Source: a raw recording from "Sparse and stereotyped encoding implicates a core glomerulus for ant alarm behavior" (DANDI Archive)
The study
The authors image odour-evoked calcium in the antennal lobe, the first smell centre of the brain, in living clonal raider ants (Ooceraea biroi). They ask how alarm pheromones are represented across glomeruli and how alike this is between individuals.

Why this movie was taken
It is one of many recordings from several ants given alarm pheromones, general odorants or paraffin oil (control); this ant belongs to the unilateral alarm pheromone set. It was not chosen for what it shows. A worker (97-104 days into adulthood; ie1-DsRed, ObirOrco-QF2, 15xQUAS-GCaMP6s) received 3% 6-methyl-5-hepten-2-one from 2.3 to 7.3 s. GCaMP6s in olfactory sensory neuron axons brightens as calcium rises. Two-photon, right antennal lobe; up is lateral, right is anterior, though the picture may be rotated or mirrored. Left: fluorescence, dim planes brightened. Right: largest dF/F among planes against the first two volumes, black 0% or less to white +150%; falls are not shown. Maximum projection of 8 of 33 planes, 15 µm apart, depths 35-140 µm, so depth is lost and activity between planes can be missed. 40 volumes, about 1.2 s apart, 0-47.18 s; 0.385 µm per pixel. Sideways movement is corrected; depth drift and bleaching are not, and movement can cause speckle, patches or bright edges on the right.

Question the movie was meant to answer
Does fluorescence in the antennal lobe change around this odour, and if so where, when and for how long?

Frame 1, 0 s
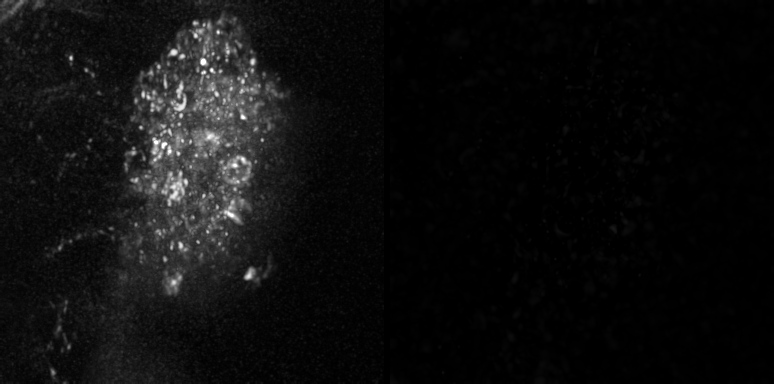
The antennal lobe is at rest before odour, its olfactory sensory axons holding only basal calcium. These axons come from antennal neurons that express Orco, the co-receptor that forms odour-gated cation channels with tuned odorant receptors. In insects generally, axons of neurons sharing a receptor converge on one glomerulus, where they synapse onto projection neurons and local interneurons. Ants have hugely expanded this receptor family, and the clonal raider ant has roughly 500 glomeruli, packed tightly here into one elongated lobe.

GCaMP6s sits only in the sensory axons, so it reports input to the lobe, not the output of projection neurons. Its resting fluorescence fills the lobe with granular neuropil, and a few rounded, brighter-rimmed profiles are probably single glomeruli with axon terminals concentrated at their edges. The brightest specks may be dense terminals or reporter aggregates, so resting brightness does not show activity.

From 2.3 s the ant will smell 6-methyl-5-hepten-2-one, a ketone used as an alarm signal in other ants. If matching receptors open, spikes should drive calcium into particular glomeruli. The dF/F map is almost empty now, but this volume is part of its own baseline, so that sets the reference and cannot rule out spontaneous firing.

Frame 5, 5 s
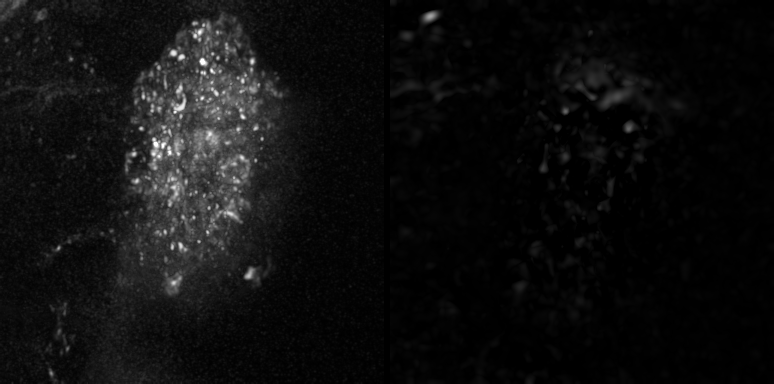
About 1.5 to 3 s into the odour, the sensory axons show no clear glomerular response yet, and the ant's brain has probably shifted in depth. Weak dF/F rises appear across the lobe by 4 s, and by 5 s broader patches form near its lateral end. A compact spot at the anterior side rises with them, to nearly 60% above baseline by 5 s, and is now the strongest signal in the lobe. The timing fits odour input: in another recording of this ant, a different alarm ketone first lights its glomeruli at about 5 s.

However, those glomeruli fill rounded areas roughly 10 µm across, whereas the compact spot is under 4 µm, about the size of a single dense terminal. A spot and thin fibres outside the lobe brighten at the same time, while the rounded, bright-rimmed glomerulus fades in raw fluorescence. Tissue moving through the widely spaced planes explains that combination better than odour input alone. The ant may be moving in reaction to the odour, but that is a guess. The lateral patches and the compact spot remain candidates. Responses to the other ketone outlasted the odour by many seconds in this ant, so persistence alone would not count against calcium; sudden losses shared with outside structures would.

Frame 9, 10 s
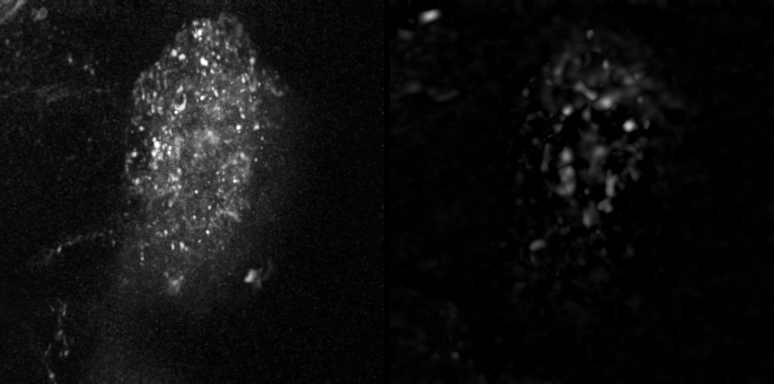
The lobe still shows no clear glomerular input that follows the odour, and the ant's brain is probably moving back and forth in depth. The lateral patches nearly vanish by 6 s with odour still flowing, and the fibres outside the lobe fade with them. GCaMP6s decays slowly, so a sustained calcium response should have held or grown. The patches return at 8 s and strengthen by 10 s, after odour has stopped, so they are now weaker candidates for odour input. The compact anterior spot behaves somewhat better: it dips at 6 s but persists through the odour and more than doubles by 10 s. Its dip and regrowth follow the lateral patches, however, which suggests a terminal sliding in and out of a plane.

By 10 s dF/F is highest so far, as compact spots and short streaks in the lateral and middle lobe. Several occupy the same places as before, as if the same terminals re-enter the planes, while the bright-rimmed glomerulus and the medial lobe are still dimmer than at the start in raw fluorescence. A rounded patch in mid-lobe has grown gently since odour began, and a posterior chain of spots joins it by 10 s. These could be delayed firing or lingering odour; a smooth decay there would support calcium.

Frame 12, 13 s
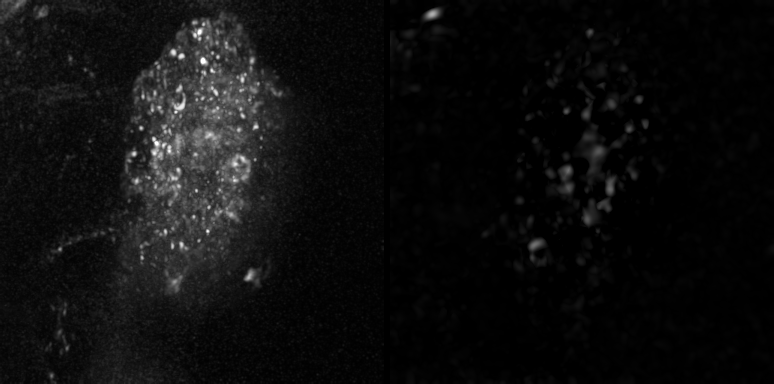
The lobe's lateral end loses its apparent signal too abruptly for calcium clearance alone, so movement is now the better explanation there. Its dF/F patches persist through 11 s and merge into curved bands at 12 s, then almost vanish by 13 s together with the fibres outside the lobe. The compact anterior spot collapses in that same volume, from about 50% to 10%, which makes it a poor candidate for odour input too. In another recording of this ant, glomeruli driven by a different ketone fade over several volumes or longer. The bright-rimmed glomerulus becomes sharper again in raw fluorescence at 13 s, as if the brain has moved back toward its starting depth, although a spot outside the lobe stays bright.

The mid-lobe patches behave differently. The central patch and the posterior chain weaken at 12 s, then partly recover at 13 s, almost 6 s after odour ended. That is not the smooth decay I proposed as support for calcium, yet their survival after the lateral signal collapses keeps delayed or prolonged axon firing possible. A small residual displacement could equally hold them up. A rounded medial profile, already raised at 10 to 11 s, dips and returns in step with them, so it adds no separate link to the odour.

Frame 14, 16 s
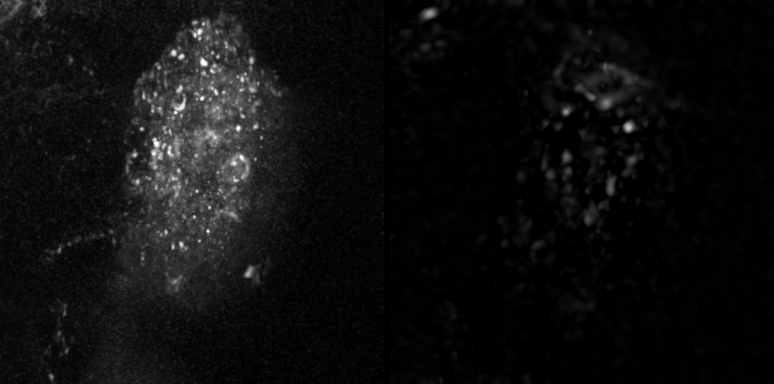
The lobe's lateral end brightens again about 8 s after odour ended, as a network of curved bands around dark centres that appears by 15 s and softens slightly by 16 s. Axon terminals at glomerular rims could give this shape if they fired, but so could the edges of glomeruli sliding through the planes. The late, repeated timing and the new speckle outside the lobe at 16 s favour movement. The compact anterior spot leaps back in the same volume as the bands, just as it was lost with them. The bright-rimmed glomerulus stays sharp this time, so its dimming is not the dependable companion of the lateral signal that my earlier notes implied; different depths may shift by different amounts.

In mid-lobe, the broad central patch fades over 13 to 16 s, as do the rounded medial profile and the posterior chain. That gradual loss would suit calcium being cleared from axon terminals, but an elongated spot on the medial side barely changes. This patchwork does not establish a shared response to the ketone.

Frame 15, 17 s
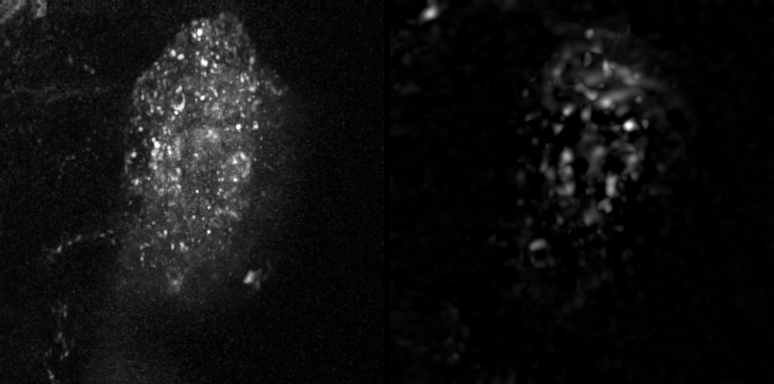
The sensory axons show another lobe-wide rise in dF/F about 10 s after the odour ended, and tissue movement remains the likelier cause. Within one volume the lobe's mean signal doubles, and the lateral curved bands, the compact anterior spot and the elongated mid-lobe spots all brighten in places they occupied before. Odour input through tuned receptors would be expected to favour particular glomeruli and to follow the stimulus. A spot outside the lobe brightens in the same volume, which fits terminals and other labelled tissue shifting between planes.

The broad central patch and the rounded medial profile also return, so their fade by 16 s was not the lasting calcium clearance I suggested. Renewed spontaneous firing, or firing linked to the ant's own movement, could also raise calcium widely, and GCaMP6s alone cannot exclude it. The bright-rimmed glomerulus keeps its raw brightness and outline while its neighbours rise, so one uniform shift of the whole brain is too simple.

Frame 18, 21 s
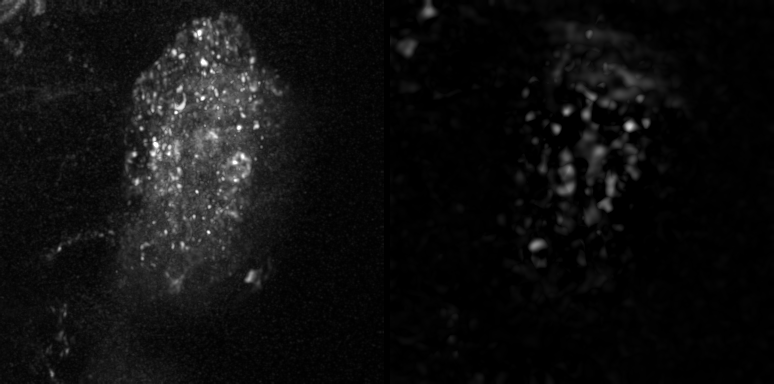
The sensory axons lose part of the lobe-wide rise, but what remains looks more like displaced tissue than lingering odour input. The lateral curved bands dim in steps from 18 to 21 s while keeping their outline. Calcium clearing from terminals after firing could fade this way, and this fall is gentler than the collapse at 13 s. However, a new patch outside the lobe appears by 19 s and strengthens, so the brain was probably still settling in depth.

In mid-lobe, the elongated spots, the central patch and the compact anterior spot dim only modestly and hold their positions, nearly 14 s after odour ended. Such persistence does not rule calcium out: in another recording of this ant, a different alarm ketone kept one glomerulus near its peak for more than 10 s after the odour stopped. That glomerulus, however, rose once and then held, whereas these spots have already come and gone together. A lasting partial offset with back-and-forth movement on top fits them better, though continued firing is possible.

The bright-rimmed glomerulus meanwhile grows slowly brighter and sharper in raw fluorescence while the rest of the lobe fades, which is not simply the reverse of the lateral signal.

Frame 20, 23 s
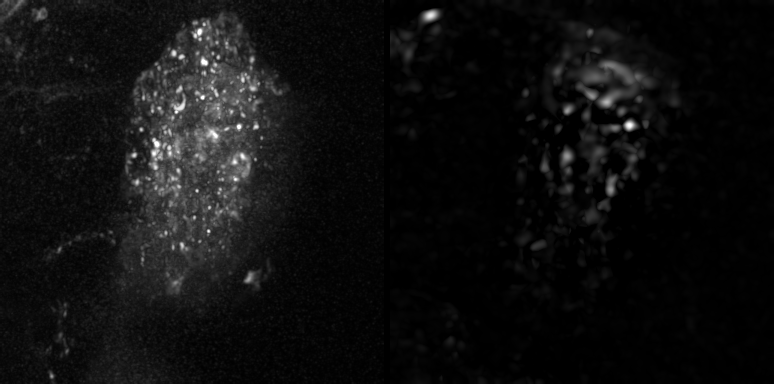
The sensory axons now show opposite changes at the two ends of the lobe, nearly 16 s after odour ended, which fits the brain tilting or deforming better than input from the ketone. Toward the lateral end, the curved bands strengthen by 22 s and again by 23 s, in much the same shape as in earlier episodes. A patch outside the lobe brightens sharply at 23 s, where there is no glomerular input to explain it.

Further medially, a rounded profile fades within one volume and stays weak. The posterior chain of mid-lobe spots also drops at 22 s, but its uppermost member recovers at 23 s while the lower ones remain dimmer. Local firing could produce such a mosaic, yet so could terminals leaving and re-entering the planes. The compact anterior spot persists and brightens, so my proposed lasting offset may hold there, but it does not describe the mid-lobe as a whole.

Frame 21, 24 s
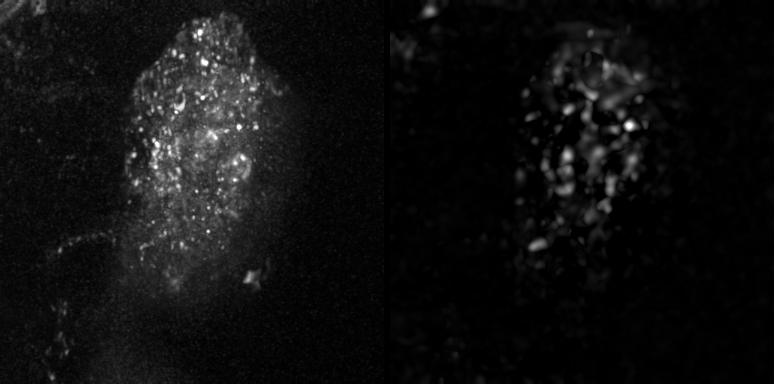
The sensory axons gain signal through the middle and medial lobe about 17 s after odour ended, while part of the lateral end falls. The change is patchy: the curved bands on the lateral end's anterior side weaken by about a fifth, yet an arc on its posterior side brightens, so the lateral end as a whole barely changes. Shared odour input gives no obvious reason for neighbouring parts to move in opposite directions, so the brain tilting or deforming still fits better.

Laterally, the weakening bands break up around a newly dark, rounded area, and the patch outside the lobe dims with them. GCaMP6s losing calcium could dim the bands, but a reshaped outline suggests different tissue now lies in the sampled planes.

In mid-lobe, the lower members of the posterior chain recover, the central patch strengthens and a medial elongated spot brightens, all in places used before. Renewed spontaneous firing remains possible there. The compact anterior spot barely changes, so it still fits either a lasting local offset or sustained activity, with no clear link to the ketone.

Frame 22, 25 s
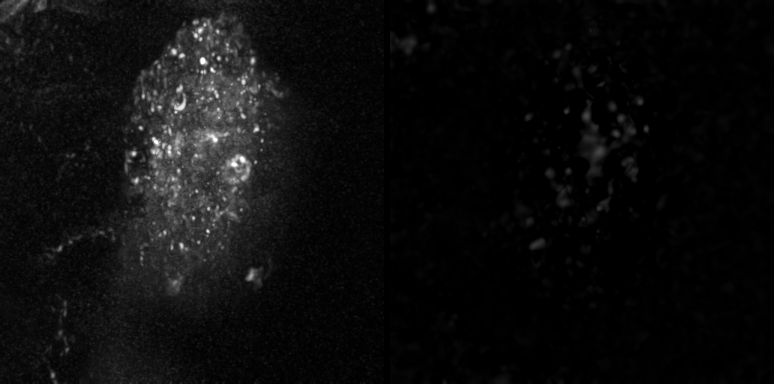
The sensory axons lose most of their apparent signal across the whole lobe within one volume, about 18 s after odour ended, and the brain has probably swung back close to its baseline depth. The lateral curved bands nearly vanish, the posterior chain breaks into faint remnants, and the patch outside the lobe dims with them. In raw fluorescence the bright-rimmed glomerulus and other rounded profiles are more sharply outlined. GCaMP6s unbinding calcium would not be expected to clear so many regions this fast, or to sharpen glomerular outlines.

The compact anterior spot, the brightest a volume ago, also collapses, so neither the lasting offset nor the sustained activity I suggested there holds up.

The broad central patch dims but keeps its general form and is now the most prominent remnant. Slow calcium clearance or continued local firing could leave it, but so could incomplete return of the tissue. Its repeated comings and goings give no clear link to the ketone.

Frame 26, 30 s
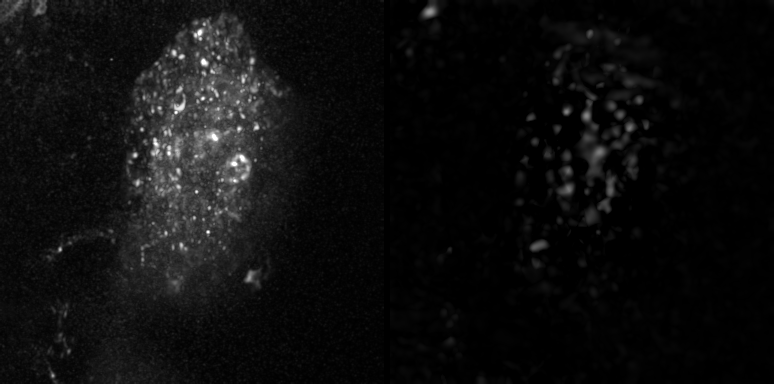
The sensory axons pass through a quiet phase and then a renewed lobe-wide dF/F rise, about 23 s after odour ended, and displacement remains the likelier cause of that rise. By 27 s the broad central patch has nearly gone, but it returns from 28 s in the same form, so its dimming at 25 s was not simply slow calcium clearance. By 30 s the posterior chain and lateral streaks are back, and a spot outside the lobe brightens sharply with them.

The quiet volumes at 27 and 28 s give the clearest view of any calcium change, because the lobe's fine texture is close to its starting state. The bright-rimmed glomerulus then shows dF/F across its whole rounded profile. In raw fluorescence it is slightly brighter than before odour although the lobe as a whole has dimmed by over a tenth, a gain of almost 20% relative to the lobe. Firing of its axons would fill a glomerulus like this. It brightened slowly after dimming during the odour, though, so this is not a prompt response, and a small depth offset remains possible.

A nearby cluster of compact spots strengthens from 27 to 29 s, and its brightest member then weakens. Local spontaneous firing is possible there, though a link to the ketone is unlikely so late.

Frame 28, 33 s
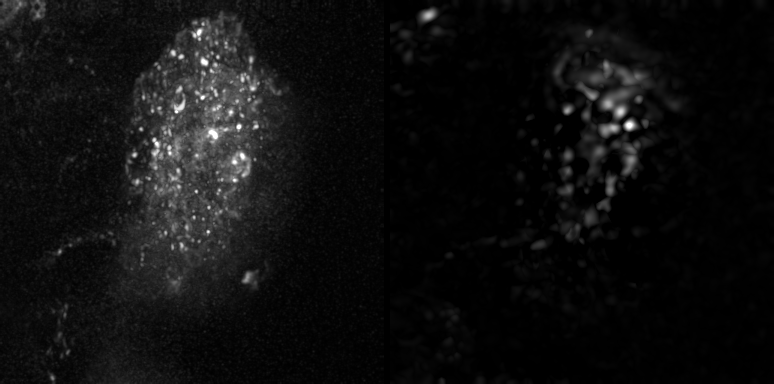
The sensory axons' apparent signal returns first at the lateral end and then widely, about 25 s after odour ended, and shifting or deforming tissue still explains this better than input from the ketone. Broad lateral bands appear by 31 s and sharpen into curves around darker centres by 33 s. The broad central patch falls at 31 s and then holds or slightly recovers, and the middle and medial lobe also gain by 33 s. A thin fibre outside the lobe gains dF/F at 33 s, as other fibres did in earlier episodes.

The compact anterior spot and its neighbours show the largest gains over both volumes, and the spot becomes the strongest signal in the lobe. Rising GCaMP6s calcium in a few axon terminals could produce this, but the spot has already risen and collapsed along with the lateral bands. The bright-rimmed glomerulus gains dF/F mainly as an arc along its anterior rim, around a dark interior. That fits a displaced rim better than firing throughout its axons, although firing confined to the rim terminals remains possible.

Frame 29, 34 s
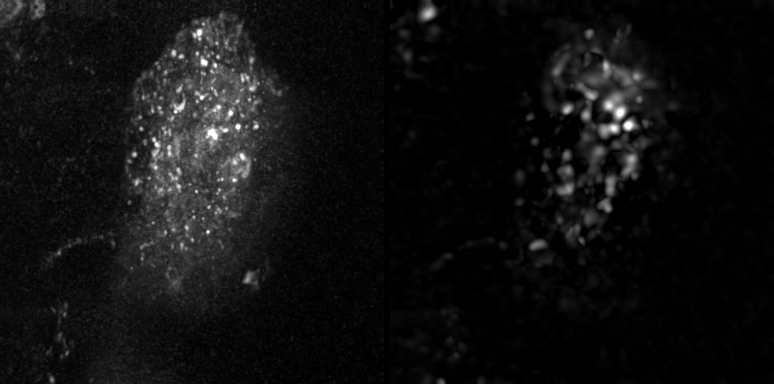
The sensory axons brighten again across the lobe about 27 s after odour ended, most likely because the brain has shifted in depth toward the posture that produced the earlier lobe-wide rises. The posterior chain, central patch and medial elongated spots all strengthen in their familiar places within one volume. The lateral bands strengthen too, so both ends are now raised together.

The strongest gain is in the cluster around the compact anterior spot, where several neighbours now nearly match it. Firing in a few sets of axon terminals could do this. However, the bright-rimmed glomerulus and a smaller ring-like profile lose their crisp outlines in raw fluorescence at the same moment, and fine streaks appear just beyond the lobe's lateral tip. Terminals moving through the planes explain all three. Spontaneous or movement-linked firing could still add to the rise, but nothing ties it to the ketone.

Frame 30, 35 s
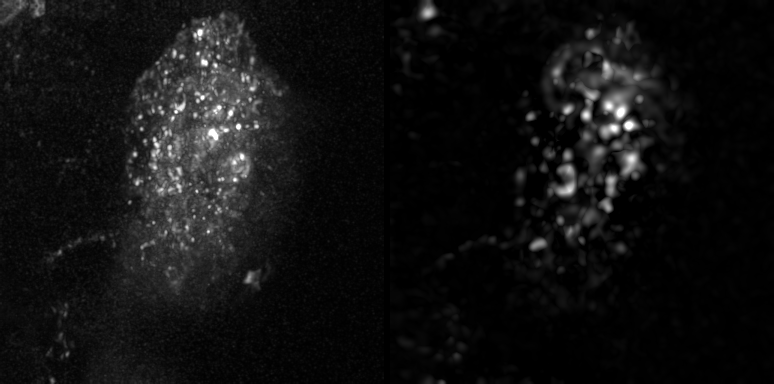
The sensory axons' lobe-wide signal climbs by another quarter about 28 s after odour ended, as if the brain has moved still further from its starting position. Nearly every region gains while keeping its pattern, and the compact anterior cluster, already near the top of the range shown, changes least. Sustained firing could also raise signal further, but a fibre outside the lobe strengthens along with it, and the angular speckle beyond the lateral tip spreads.

The clearest change of shape is in the posterior chain, where two lower members join into a brighter hook around a darker centre. Terminals along one glomerulus's rim could be gaining calcium together, although a rim sliding into the sampled plane would look the same. The bright-rimmed glomerulus gains dF/F on one side only, while its raw outline blurs slightly further, which again favours displacement over firing throughout its axons. None of this points to lasting input from the ketone.

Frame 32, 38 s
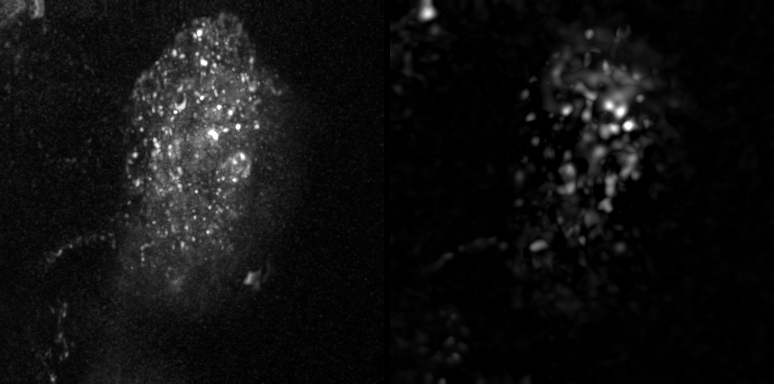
The sensory axons hold their lobe-wide pattern through 36 s, then lose part of it by 38 s, about 30 s after odour ended, probably as the brain moves partway back toward its baseline depth. The posterior hook dims and splits again into two separate spots, and the sharp lateral curves soften into a diffuse band. Calcium clearing from terminals could dim these structures, but the bright-rimmed glomerulus regains a crisper raw outline and the angular speckle beyond the lateral tip shrinks, which fits returning tissue better.

The compact anterior cluster dims much less and keeps its arrangement. Continued firing there remains possible, as does a smaller return of that part of the lobe.

The fibre outside the lobe nearly vanishes at 36 s while the lobe stays unchanged, then reappears as the lobe dims. It was therefore weaker evidence for shared displacement at 35 s than I implied, and different regions probably move separately.

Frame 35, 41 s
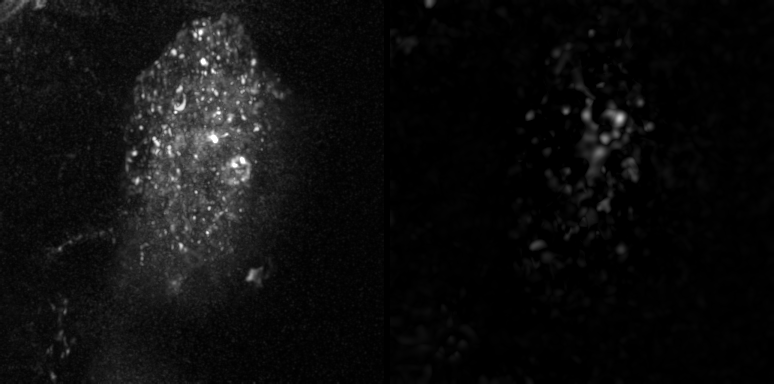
The sensory axons hold most of their apparent signal through 40 s, then lose it across the lobe within one volume, about 33 s after odour ended, most likely because the brain swings back toward its baseline depth. The lateral bands and posterior chain shrink to faint remnants, and the patch outside the lobe, which receives no glomerular input, collapses with them. The bright-rimmed glomerulus brightens and sharpens in raw fluorescence from 40 to 41 s. This repeats the collapse at 25 s, and GCaMP6s losing calcium would not be expected to clear so much so fast.

The compact anterior spot almost disappears, which weakens the continued firing I left open there at 38 s. One neighbour and the central patch survive at lower strength. Residual displacement could hold them up, as could local spontaneous firing. The fibre outside the lobe fades a volume earlier, again suggesting that regions move separately.

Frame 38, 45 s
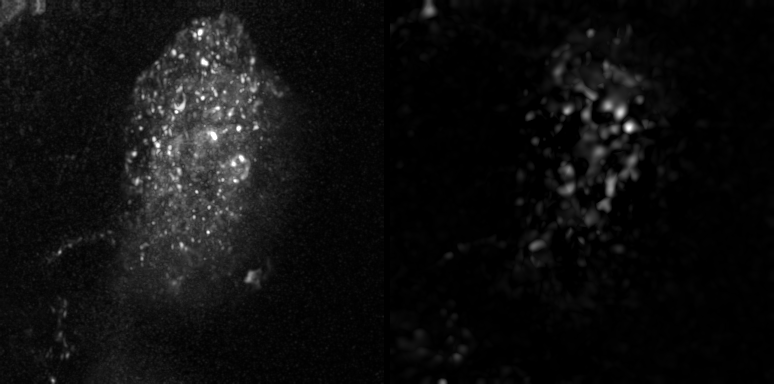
The sensory axons regain a lobe-wide dF/F rise by 45 s, almost 38 s after odour ended, most likely because the brain is drifting back to its displaced position. The rise builds over about three volumes: little changes by 42 s, the posterior chain and medial elongated spots strengthen by 44 s, and broad lateral bands follow at 45 s. The patch outside the lobe brightens too. Gradual rises ending in abrupt collapses, as at 25 and 41 s, are the reverse of a typical GCaMP6s transient, which rises quickly and decays slowly.

The bright-rimmed glomerulus repeats its behaviour of 27-30 s: its rounded dF/F profile breaks into an elongated streak while its raw fluorescence dims and its neighbours rise.

The compact anterior spot climbs from almost nothing to the strongest signal, whereas the central patch barely changes. Spontaneous firing could contribute to either, but neither shows a link to the ketone.

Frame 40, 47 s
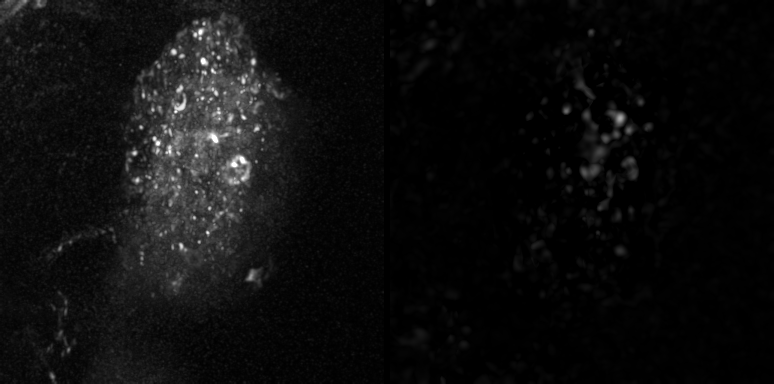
The sensory axons hold the lobe-wide pattern at 46 s, then lose most of it within one volume, almost 40 s after odour ended, most likely because the brain swings back toward its baseline depth again. The lateral bands first dim on their anterior side, leaving arcs around a dark centre, then nearly vanish with the patch outside the lobe. The bright-rimmed glomerulus regains its crisp raw outline and a rounded dF/F profile, as it did in earlier returns.

The compact anterior spot collapses while a neighbour survives, and a two-lobed patch emerges at the medial edge of the dimmer central patch. Local spontaneous firing could produce these remnants, but so could incomplete return of the tissue.

Across the recording, no glomerulus shows a clear rise that begins with the ketone and outlasts it as a single event. This ant's axons can respond that way: in another recording, a different alarm ketone lights several rounded glomeruli that come on within about 2 to 5 s and fade over several seconds to tens of seconds. The bright-rimmed glomerulus does end about a fifth brighter relative to the lobe than it began, but it got there slowly and after the odour. Movement could still mask a weak response, and responding glomeruli could lie between the sampled planes.

